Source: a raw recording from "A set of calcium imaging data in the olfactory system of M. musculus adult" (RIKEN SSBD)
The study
In vivo two-photon GCaMP imaging of sensory neurons, their axon terminals in olfactory bulb glomeruli, and mitral/tufted cells, comparing activity during nasal airflow (natural breathing, artificial sniffing or continuous flow) and during odors at several dilutions.

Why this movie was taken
It is one trial of many in an odor series, not chosen for what it shows, so it may be uneventful. A tracheotomized mouse expresses GCaMP3 (brighter when calcium rises); the signal is attributed to mitral/tufted dendrites in glomeruli (inferred). Odor: octylamine 1:100 for 12 s (name and dilution inferred from a file label). Artificial sniffing, one cycle per 0.6 s (inferred). No stimulus or breathing trace exists; onset near 55 s is only an estimate, putting the end near 67 s. Both panels show the same 362 x 24 µm strip, 0.66 µm per displayed pixel. Top: fluorescence, lightly smoothed. Bottom: dF/F against the mean of 48-53 s, 4 µm blur, offset not subtracted: black no change, red +30%, yellow +80%, white +150% or more, blue -25%, cyan -50%. 289 frames, 0.097 s apart, each the mean of 3 scans, cover 48.0-75.8 s of an 81 s recording. No motion or bleaching correction. No structure is labelled.

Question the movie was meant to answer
Does fluorescence in this strip change around the odor exposure or with the sniff cycle, and if so where, when and in which direction?

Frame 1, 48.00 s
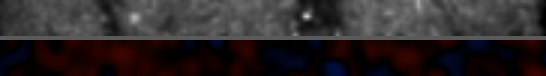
Mitral and tufted cells, the output neurons of the olfactory bulb, each send a primary dendrite into a glomerulus, where its tuft receives glutamate from the axons of sensory neurons that share one odorant receptor. Periglomerular and short-axon cells shape that input by inhibition, so an odor can raise calcium in one glomerulus and lower it in its neighbor. Nasal airflow matters too: in other work, sensory neurons respond to airflow itself, and sniffing imposes a rhythm on the bulb. Here the tracheotomy separates breathing from nasal flow, so artificial sniffs, about one per 0.6 s, can drive the nose before octylamine, an amine, arrives near an estimated 55 s.

The tissue now appears to be at its pre-odor baseline. GCaMP3 gives moderate, finely textured fluorescence along most of the strip, as expected of dendritic neuropil with resting calcium. Dark gaps interrupt it, probably blood vessels or spaces between glomeruli, and the few compact bright spots could be small cell bodies, dendrites in cross-section or autofluorescent deposits. Departures from baseline are weak, patchy and of both signs, without a glomerulus-sized response. A weak rise is somewhat more extensive on one side of the central dark gap, but one 0.1 s frame cannot separate sniff-locked calcium from noise.

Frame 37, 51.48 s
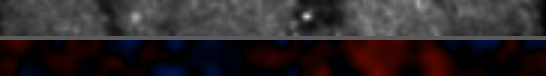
One glomerulus already follows the artificial sniffs before any odor response. In the neuropil just beyond the central gap, across roughly 70 µm, tuft calcium peaks about every 0.6 s, at 48.48, 49.06, 49.64, 50.2-50.3, 50.8 and 51.48 s. The tuft average swings about 10% from peak to trough. Cycles vary in size: the largest peak reaches about +11% near 49.06 s, while those at 50.2-50.8 s barely reach baseline.

Tufts of mitral and tufted cells sharing a glomerulus receive common input, so a rhythm this regular probably reflects each sniff driving their sensory axons. In other work, airflow alone excited sensory axons in about half of glomeruli (PMC13116878). No airflow trace confirms the timing here, but the period matches the inferred sniff cycle.

The rhythm is local. Neuropil toward the far end of the strip shows almost none, and the rest only a faint ripple near 1%, so tissue movement is an unlikely cause.

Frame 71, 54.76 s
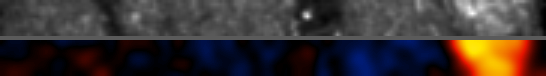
A second glomerulus, beside the sniff-following patch and at the far end of the strip, switches on abruptly. Its tufts sit at baseline through 54.56 s, reach about +13% at 54.66 s and +63% at 54.76 s across roughly 50 µm, and bright, branch-like dendrites appear. The timing fits octylamine arriving: sensory axons sharing a responsive receptor probably release glutamate together, depolarizing the tufts and opening calcium channels and NMDA receptors. In three repeat octylamine trials the onset shifts by up to 0.6 s yet falls at nearly the same point of the 0.6 s rhythm, so the first effective sniff of odor explains it better than a spontaneous burst.

The neighboring patch keeps pulsing, with peaks near 52.05, 52.6, 53.2, 53.8 and 54.47 s. The low moments between them, to about -10%, are sniff troughs rather than lasting inhibition, although its average drifts slightly down. It is falling again, to -7%, as the new responder ignites. The two signals meet at nearly the same slanted border, supporting separate glomeruli. The rest of the strip shows no clear response.

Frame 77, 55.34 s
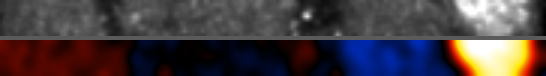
The responding glomerulus has recruited its tufts to near-maximal signal in about 0.2 s: calcium signal climbs from about +63% to +145% by 54.95-55.05 s, with its core at the display limit, then eases to about +127% at 55.24 s. The edges barely advance, so the same dendrites are loading more calcium rather than the response spreading. The high plateau probably combines continued sensory drive with GCaMP3's slow decay.

At the opposite end, a third domain turns on weakly. Neuropil across roughly 85 µm, ending just past the narrow dark gap, rises together to about 6% at 55.24 s and 10% at 55.34 s, roughly one sniff after the first. This could be a less sensitive glomerulus, but two frames leave that provisional.

The neighboring patch is now truly suppressed. Its sniff peak, due near 55.07 s, fails to appear, and its calcium sinks to about -14%, below every pre-odor trough, so a reference raised by its earlier peaks cannot explain the loss. Lateral inhibition through periglomerular or short-axon cells could cause it, as could odor lowering its sensory drive: in other work, calcium suppression in these tufts was nearly always accompanied by reduced glutamate input (PMC8059884).

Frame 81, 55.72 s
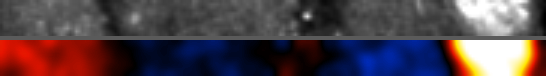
The third domain is now confirmed as a real, slower response. Its tufts climb together from about 10% to 23% over 0.4 s, near 28% in places, and the neuropil brightens in raw fluorescence too. The rise now ends close to the narrow dark gap rather than clearly beyond it, as expected if the gap borders a glomerulus. Its slow ramp, against the first responder's jump, probably reflects weaker or later sensory drive by octylamine, with calcium summing across sniffs.

The strong glomerulus recovers from its slight easing and peaks again at 55.63 s, 0.58 s after its first peak, with most of its core at the display limit. Both peaks fall where the neighbor's pre-odor rhythm would have peaked, so a second sniff probably renewed the sensory drive.

The neighboring patch stays near -14% and misses the sniff peak that is now due, with no visible pulse at all. The strip's middle sits about 3-5% below baseline. This dip is small but recurs in repeat trials, so weak odor-linked suppression is more likely than noise.

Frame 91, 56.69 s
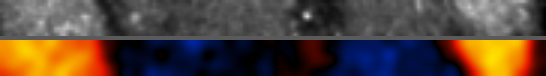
The two odor-responsive glomeruli now move in opposite directions. The slower one keeps recruiting calcium in its tufts, from about 23% at 55.72 s to 45% at 56.20 s and 65-67% by 56.49-56.59 s, then eases to 61%. It climbs in steps about one sniff apart, all within the same border, as expected if each sniff of odor adds calcium before the last has cleared.

The strong glomerulus makes a third, smaller peak near 56.1-56.2 s, continuing the 0.58 s spacing of the first two, so its drive is most likely sniff-locked. It then fades quickly, from about +136% at 56.20 s to 68% at 56.69 s, and its bright dendrites dim in place. If octylamine is still flowing, its drive is probably falling through receptor adaptation, depression of sensory terminals or GABAergic feedback. In other work, habituation of glomerular odor responses arose mainly in the nose (PMC4585128), though after longer exposure.

The patch beside it stays suppressed near -14% through 56.49 s and skips another sniff, then begins to lift to -10% as its neighbor fades. That order would suit lateral inhibition, but does not exclude recovering sensory input.

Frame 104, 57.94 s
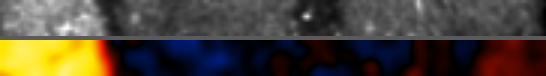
The strong glomerulus has nearly switched off while the slower one stays on. Its signal falls smoothly from about 68% to 25% by 57.27 s and 9% by 57.94 s, halving every 0.4 s, and its bright dendrites fade back into the neuropil. No rebound appears over two expected sniffs, so its tufts probably lost most of their drive after the 56.2 s peak; the tail would then largely be calcium clearance and GCaMP3 decay.

The slower glomerulus keeps loading calcium in sniff-sized steps, to about 86% at 57.17 s, a dip to 79%, then about 90% by 57.75-57.94 s. If octylamine drives this climb, odor loss cannot explain the other's fade; adaptation or inhibition local to that glomerulus fits better.

The suppressed patch begins to follow the sniffs again. Small peaks near -5% appear at 56.88 and 57.46 s, in step with its pre-odor rhythm, although its calcium remains below baseline. Sensory drive is therefore returning before the suppression has fully lifted.

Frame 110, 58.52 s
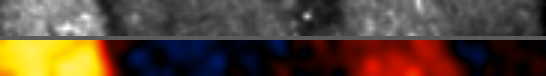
The patch beyond the central gap, sniff-following before the odor and then suppressed, has switched back on. Its tufts go from about baseline at 57.94 s to 13% at 58.14 s, hold for about 0.3 s, then reach about 20% by 58.52 s. The first step lands on its 0.6 s rhythm. Fine branch-like processes brighten in place, and the rise covers about the same 70-80 µm as the pre-odor pulses, so this is the same glomerulus regaining shared drive.

Repeat octylamine trials show the same return after the same kind of suppression, which argues against a chance spontaneous burst. Release from inhibition as the strong neighbor fades, now to about 1%, is possible, as is late odor input riding on each sniff.

The slow glomerulus reaches its highest level, about 110%, at 58.23 s before settling near 90%, so the patch returns while this other responder is at its peak. Inhibition scaled to total bulb activity would not predict that. The middle of the strip remains slightly below baseline, so the rise is local.

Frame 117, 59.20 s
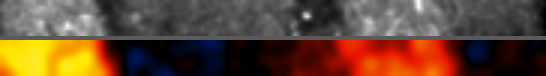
The glomerulus beyond the central gap is now driven harder than by any pre-odor sniff. Calcium in its tufts rises from about 20% to 36% by 58.81 s, eases to 28% at 59.00 s, then recovers to 35% and is still climbing at 59.20 s, when its margin beside the gap fills in too. Fine dendritic branches brighten in place, so shared input to the same tufts is strengthening rather than tissue moving. The dip separates two sniffs and falls where the running 0.6 s rhythm predicts, so each sniff is adding drive on top of a rising level. Late octylamine input or release from inhibition could raise that level.

The strong glomerulus beside it is back to flicker around baseline, and the two still part at the same slanted border. The slower glomerulus begins to sag, from about 96% at 58.81 s to 78%, most clearly in part of its tuft, perhaps as early adaptation. It stays strongly active, so any odor drive probably continues. The middle of the strip returns from its weak dip to baseline.

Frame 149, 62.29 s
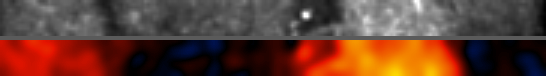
The two active glomeruli trade places while octylamine is probably still present. The slow responder loses calcium gradually, from about 78% to 25%, halving roughly every 1.8 s. That is several times slower than the strong glomerulus's decay, so its drive is probably waning through receptor adaptation, terminal depression or GABAergic feedback, rather than stopping abruptly.

The glomerulus beyond the central gap instead beats with the sniffs. Its tuft peaks at 59.39, 59.97, 60.55, 61.13 and 61.80 s, growing from about 46% to 62%, with troughs near 37-47%. A drive renewed about every 0.6 s, on a raised level, fits odor or airflow reaching its sensory axons with each sniff better than a self-sustained burst.

Inside the gap, the round spot rises to about 30%, and a thin process reaching toward the glomerulus brightens to about 40%. The spot could therefore be a living cell or a dendrite in cross-section rather than an inert deposit. The process pulses nearly in step with the tuft, as a dendrite of that glomerulus would; the spot shows no clear rhythm, so they need not belong together. The strong glomerulus stays near baseline.

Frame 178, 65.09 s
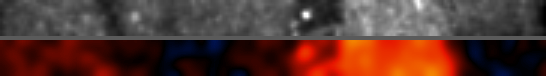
The slow odor responder is nearly spent, while the glomerulus beyond the central gap holds its drive. Calcium in the slow responder falls from about 25% to 10%, probably from adaptation or feedback inhibition. The other tuft keeps beating with the sniffs, peaking near 54-64% at 62.38, 62.96, 63.6, 64.12 and 64.80 s and sinking to about 39-48% between, with no sustained loss. Each peak renews calcium that would otherwise decline, so sensory drive is probably still arriving on every sniff.

The slow responder's decline is uneven: it dips to 16% by 62.77 s, recovers to about 23% at 63.73 s, then falls to 13% by 64.41 s. That swing spans more than two sniffs, so it is a slower change in drive; its own sniff ripple is only about 1-2%.

The thin process in the gap brightens with the adjoining tuft's largest peak at 64.12 s, suggesting a dendrite sharing its input. The middle of the strip ripples weakly with the sniffs, a few percent above baseline. The strong first responder stays at or slightly below baseline, without a second response.

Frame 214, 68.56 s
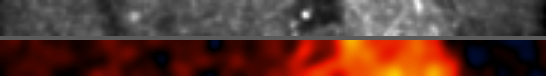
The glomerulus beyond the central gap keeps beating past the estimated odor end near 67 s. Its tuft peaks near 48-56% at 65.4, 66.0, 66.5, 67.2, 67.8 and 68.4 s and falls to about 32-39% between, so the drive still arrives sniff by sniff. Lingering octylamine could maintain it, as could airflow acting on sensory axons or tufts left more excitable; self-sustained excitation alone would not keep this beat.

Two other territories change at about the time the odor should stop. The slow responder falls to about 3% at 66.24 s, rises briefly to 17% at 67.11 s within its own border, then fades again. The strip's middle steps up next, from about 3% to 13% at 67.50 s, and then holds near 9%; this step stops at the narrow gap. Both events recur at nearly the same time in three repeat trials, which makes focus drift unlikely and suggests off-responses: a rebound in one glomerulus and release from weak suppression in the other. An airflow change at the valve is an alternative. In other work, some juxtaglomerular neurons respond to odor offset (PMC3578271).

The first responder stays slightly below baseline, with no off-response. The process in the gap runs visibly into the active tuft, supporting its identity as a dendrite.

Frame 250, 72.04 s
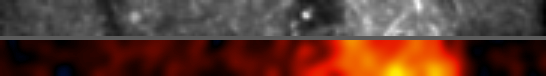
The glomerulus beyond the central gap still beats with the sniffs about 5 s after the estimated odor end. Its tuft peaks at about 0.6 s intervals, reaching 48-62% with the largest near 70.20 s, and falls to about 35-37% in between, with the same hot spots and fine dendrites inside unchanged borders. The swing between peak and trough is somewhat larger than at 60-67 s, while the average level is unchanged or slightly lower, so each sniff now stands out more. Lingering octylamine, or sensory axons or tufts left more responsive to airflow, could explain this; neither can be tested here.

The process in the gap pulses with the tuft and eases slightly, to about 30%. The round spot varies around 20-30% with little relation to the tuft, and slight focus drift could affect so small a structure.

The strip's middle holds its raised level near 8-9%, so its step at the estimated odor end was not a passing flicker. The slow responder sinks from about 6% to 2%, and the first responder stays near or slightly below baseline.

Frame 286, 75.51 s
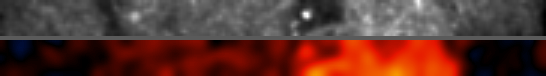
The glomerulus beyond the central gap is losing drive only slightly, about 8 s after the estimated odor end. Its tuft still peaks near 48-54% with each sniff, at 72.61, 73.3, 73.77, 74.45 and 75.03 s, and the average over whole cycles slips from about 41% to 38%, inside unchanged borders. At 75.51 s it is rising out of a trough, so its lower value there is a sniff phase, not a shutdown. GCaMP3's decay alone cannot explain such long activity, since the first responder's signal halved every 0.4 s; input must keep arriving.

The process in the gap holds at about 30-40% and pulses in step with the tuft, as expected of a dendrite sharing its input.

The strip's middle keeps its raised level and edges up, from about 9% to 12%, with a brief 16% at 74.74 s, still stopping at the narrow gap. A faint sniff ripple of 1-2% in it runs almost half a cycle out of step with the active glomerulus, which argues for its own input or for rhythmic inhibition, not scattered light. The slow responder stays near baseline, and so does the first responder.

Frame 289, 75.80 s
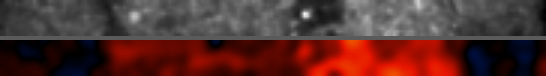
The glomerulus beyond the central gap is still beating as the movie ends. Its tuft peaks at about 40% at 75.61 s and falls to 26% in the last frame, the same depth as the trough before it, so the drop is the falling phase of one sniff rather than shutdown. The peak is lower than earlier ones, but one weak cycle does not show a trend, and even its trough stays above the largest pre-odor peaks. The process in the gap dims in the same frame, as it has with earlier troughs.

The strip's middle keeps its weak rise, about 11-12%, still bounded by the narrow gap. The slow responder sits near baseline, and so does the first responder.

Overall, three neighboring glomeruli showed separate time courses around the estimated odor period: brief and strong, slow and adapting, and suppressed then persistently active. The last followed the sniffs before the odor, lost that rhythm as the first one fired, and regained it. Separate receptor inputs and local inhibition probably explain this. The sequence repeats across octylamine trials, so odor very likely caused it, although no blank trial or stimulus trace is available.

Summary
Sensory axons sharing one odorant receptor excite mitral and tufted dendrites within a glomerulus, while local interneurons restrain them. GCaMP3 reports the resulting calcium in those tufts. Before the estimated odor onset, one glomerulus beyond the central gap pulsed about every 0.6 s, swinging roughly 10%. Its neighbor at the far end jumped to 63% by 54.76 s, made three peaks 0.58 s apart at or near the display limit until about 56.2 s, and was back at baseline by about 58.5 s. As it fired, the pulsing glomerulus lost its rhythm and sank to about -14%, below every earlier trough. At the opposite end, a third glomerulus began rising near 55.24 s, climbed in sniff-sized steps to about 110% at 58.23 s, and faded to 10% by 65.09 s. The suppressed glomerulus returned from about 58.1 s, reached peaks near 60% by 61.80 s, and kept beating to the end. Near 67.1-67.5 s the third glomerulus rose briefly and the strip's middle stepped up by about 6% and stayed up. Borders stayed largely fixed, so neighboring glomeruli probably received separate sensory input, shaped further by adaptation and inhibition.

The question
Yes, on both counts. Around the odor, the far-end glomerulus rises strongly and briefly (54.66-57.94 s), the opposite one slowly (55.24-65.09 s), and the one beyond the gap is first suppressed (about 54.8-57.9 s), then persistently raised (58.14-75.80 s). The middle dips about 4% early in the odor and steps up near the estimated odor end. Fluorescence also follows the inferred sniff cycle: the glomerulus beyond the gap oscillates with a 0.60 s period before and after its suppression, keeping nearly the same phase, while the adjoining far-end neuropil shows almost none before the odor. The same sequence occurs in three repeat octylamine trials, so octylamine very likely caused it. Without stimulus or airflow traces, or a blank trial, the link to sniffs and odor remains inferred from timing.

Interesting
1. A sniff-following glomerulus loses its rhythm for about three sniffs (55.07-56.28 s) as its neighbor responds. Lateral inhibition is one explanation; odor lowering its sensory drive is another, since other work found such suppression nearly always accompanied by reduced glutamate input (PMC8059884). The suppression is clear, its cause open. Imaging sensory terminals or glutamate in the same glomerulus, with local GABA-receptor block, would separate these.

2. That glomerulus then beats with every sniff for about 9 s past the estimated odor end, with somewhat larger swings than during the odor. Lingering odor, or sensory axons or tufts left more responsive to airflow, could sustain it. The locking argues against recurrent excitation alone. Stopping the airflow after the odor, and switching to clean air with a recorded odor trace, would test this.

3. The first responder ignites at nearly the same phase of the rhythm in all four trials (within about 0.03 s, though its onset shifts by 0.6 s), yet fades while the slow one is still loading. The ignition suggests that one sniff delivers the odor; the fade suggests glomerulus-specific adaptation or feedback. Confidence is high for the timing, moderate for the cause. Varying odor onset within the sniff, and odor duration, would test both.

4. At the estimated odor end, a brief rise in the slow glomerulus and a lasting step in the middle recur across trials. They look like off-responses, but a valve-related airflow change could mimic them. Varying odor duration and adding blank valve switches would decide.

